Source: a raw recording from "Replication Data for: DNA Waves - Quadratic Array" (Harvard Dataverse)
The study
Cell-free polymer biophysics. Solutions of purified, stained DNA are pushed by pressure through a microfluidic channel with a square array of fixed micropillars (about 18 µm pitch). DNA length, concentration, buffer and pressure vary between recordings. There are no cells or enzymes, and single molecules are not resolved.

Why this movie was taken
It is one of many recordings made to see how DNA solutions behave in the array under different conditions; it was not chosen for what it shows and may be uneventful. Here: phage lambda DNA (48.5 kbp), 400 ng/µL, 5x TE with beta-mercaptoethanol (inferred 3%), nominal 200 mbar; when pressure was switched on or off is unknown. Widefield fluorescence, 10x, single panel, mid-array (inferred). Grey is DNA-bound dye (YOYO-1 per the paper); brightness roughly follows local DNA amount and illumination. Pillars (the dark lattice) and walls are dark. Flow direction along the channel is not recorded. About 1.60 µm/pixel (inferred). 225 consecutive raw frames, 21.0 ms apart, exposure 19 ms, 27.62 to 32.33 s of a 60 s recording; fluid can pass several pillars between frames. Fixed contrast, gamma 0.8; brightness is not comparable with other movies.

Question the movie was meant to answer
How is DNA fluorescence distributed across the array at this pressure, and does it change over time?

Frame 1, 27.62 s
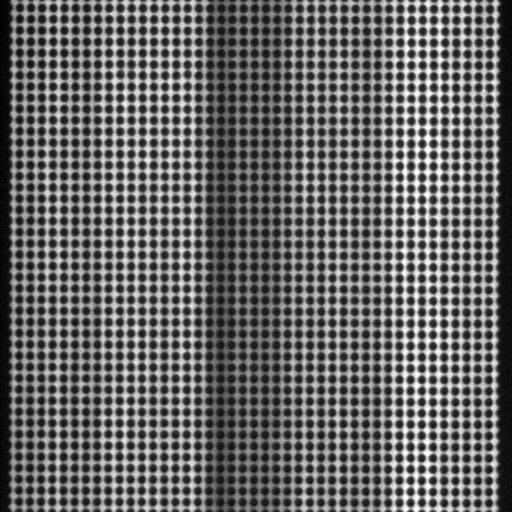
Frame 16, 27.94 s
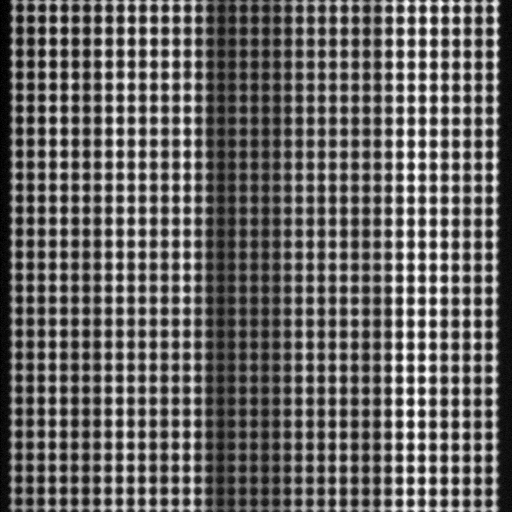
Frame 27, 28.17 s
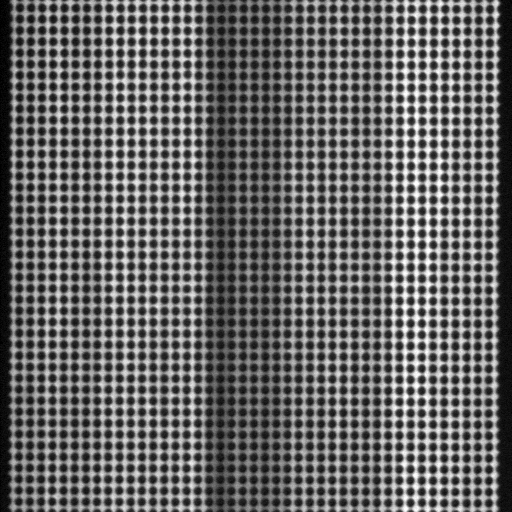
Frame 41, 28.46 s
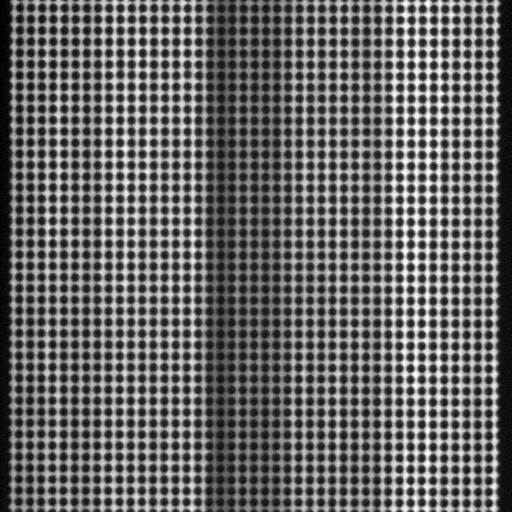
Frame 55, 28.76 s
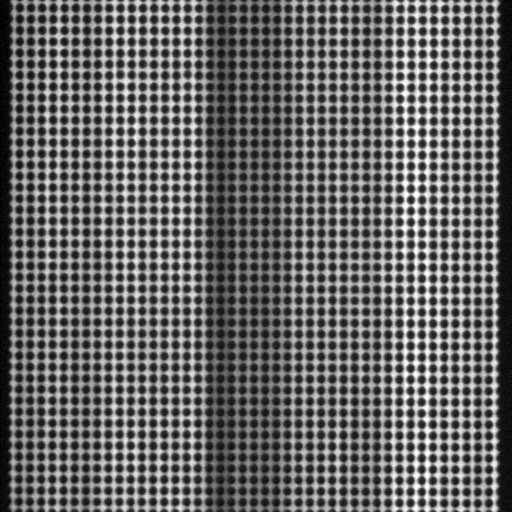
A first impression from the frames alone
Streams with very different DNA-dye signal flow at nearly the same speed. The frames show the two poorest gaps carrying under half the signal of the adjacent richer solution. The faint stretches nevertheless travel at about 0.63-0.65 mm/s in poor and rich lanes alike, within about 10%. If signal tracked DNA amount, a semidilute solution with half the DNA would be expected to be less viscous and to run faster under a shared pressure gradient. Possible explanations (inference): dye per DNA differs more than DNA does; shear thinning brings the viscosities together; sideways pressure coupling evens out the speeds; or the fluctuation speed is not the true fluid speed.

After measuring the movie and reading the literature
Dim and bright DNA streams move nearly equally fast
In two recordings of DNA solution pushed through a forest of tiny pillars, steady streams with less than half the fluorescence of their neighbours carry faint brightness marks at nearly the same speed, equal or up to roughly a fifth faster depending on how speed is measured, and the cause is untested.

No bead, second-dye or viscosity test exists for this sample, so the cause is untested. What can be seen is this: in 2 of 2 trackable movies, a stationary dim stream in a DNA solution carries faint marks nearly as fast as its brighter neighbours.

At nominal 200 mbar the two dimmest gaps between pillars carry 0.43 of the signal of nearby bright gaps. Averaging over one pillar pitch is essential, because the raw correlation locks to the lattice. With it, marks in the dim gaps travel at 0.66-0.67 mm/s against a median of 0.64. The pooled dim/bright ratio is 1.04 (95% 0.96-1.17), and an injected 1.38-fold difference comes back as 1.41. One gap of ordinary brightness runs about a third slower in both movies, so the method sees real differences. Dim-lane marks are not leaked light: neighbouring lanes fluctuate almost independently.

The equality is not exact. Over the shortest lags the dim lane is faster, 1.18 (1.03-1.28) here and 1.10 (1.03-1.17) at 150 mbar; over longer lags the ratios fall to 1.01 and 1.04. Without removing slow drift the estimates range from 0.85 to 1.28. So the first reader's 'within about 10%' is right for longer tracking and too tight for short tracking. Each movie is a 4.7 s excerpt.

The 150 mbar movie has its dim lane elsewhere, with 0.41 of the bright signal, and at 400 mbar there is none. The stripe therefore belongs to the liquid and not to the chip or lamp. The 400 and 500 mbar movies could not be tracked, and 2000 mbar was not tried.

Speed rises from 0.41 to 0.64 mm/s between 150 and 200 mbar. At face value that is shear thinning with DNA still supplying at least a third of the resistance, and a lane with under half the DNA should then run roughly 1.4 times faster. This estimate rests on two nominal pressures. Less dye per DNA in the dim stream is my leading explanation (about 40%): YOYO-1 stains lambda DNA unevenly, and related work stains sparsely, although heat and salt even it out. Real dilution with a modest speed-up is close behind (30%), favoured by the short lags. That the marks do not follow the whole fluid remains open (25%). Sideways pressure coupling is unlikely.

The nearest opened paper, PMC10893274, uses the same solution and array but does not compare lane speed with brightness in the parts read. The source paper could not be opened. The remaining novelty is small, and a staining or mixing cause is plausible; bead tracking would decide.

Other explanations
(1) DNA really is lower in the dim lane and it runs modestly faster, the effect being weakened by shear thinning (about 30%). For: short-lag ratios 1.10-1.18 with 95% limits above 1 in both movies, negative 150 mbar slope, De near 83 (inference from a check values). Against: longer lags give 1.01-1.04. (2) Fluctuation speed is not fluid speed, or reports only the labelled part of a depth-stratified stream (about 25%). For: apparent speed depends on lag (median 0.55 short, 0.76 incremental), depth unresolved. Against: the same gap x=360 reads slow in both movies. (3) Sideways pressure coupling evens speeds (under 5%). Against (inference): equalised pressure gives a shared gradient, which lets speeds differ with viscosity; x=360 stays 31-37% slow among faster lanes. (4) Optical bleed, illumination or image processing makes the lane (under 3%). Against: lane moves between movies; leakage correlation about 0.

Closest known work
Nearest: PMC10893274 (opened; selected sections and keyword passages): same group, DNA concentration, buffer, dye and quadratic array; waves, depletion zones, De from mean flow rate. Left as new: lane-by-lane speed against brightness in stationary low-pressure streams, not seen in the parts read. PMC10603618 (opened, keyword passages): triangular pillars; mean velocity against pressure, co-flowed YOYO-1 and YOYO-3 streams; says waves have higher local viscosity. PMC3799460 (opened, keyword passages): uneven YOYO-1 staining of single lambda molecules, no streams. PMC9611613 (opened, keyword passages): staining at 50 C for 2 h, high salt to even staining, unsteady concentrated streams. PMC7722355 (abstract only): miscible displacement with viscosity variation.

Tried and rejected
Raw per-row correlation: pitch-locked, 0.40-0.82 mm/s, poorest gap 0.82; rejected. 400 and 500 mbar tracking: speeds scatter or jump, discarded. 2000 mbar not tracked. No-drift-removal variant is reported but unreliable. Searches for lambda DNA flow curves found nothing usable. Processing as a cause: the dark lane is visible in raw frames; equality itself is sensitive to lag choice, drift removal and pooling. Each movie is a 4.7 s excerpt, so longer-term stability is unknown. My first version called the short-lag difference insecure; pooled bootstrap shows it in both movies, so I narrowed the claim. 'Mid-channel' is loose: poorest gaps lie 30-40 px from the midline.

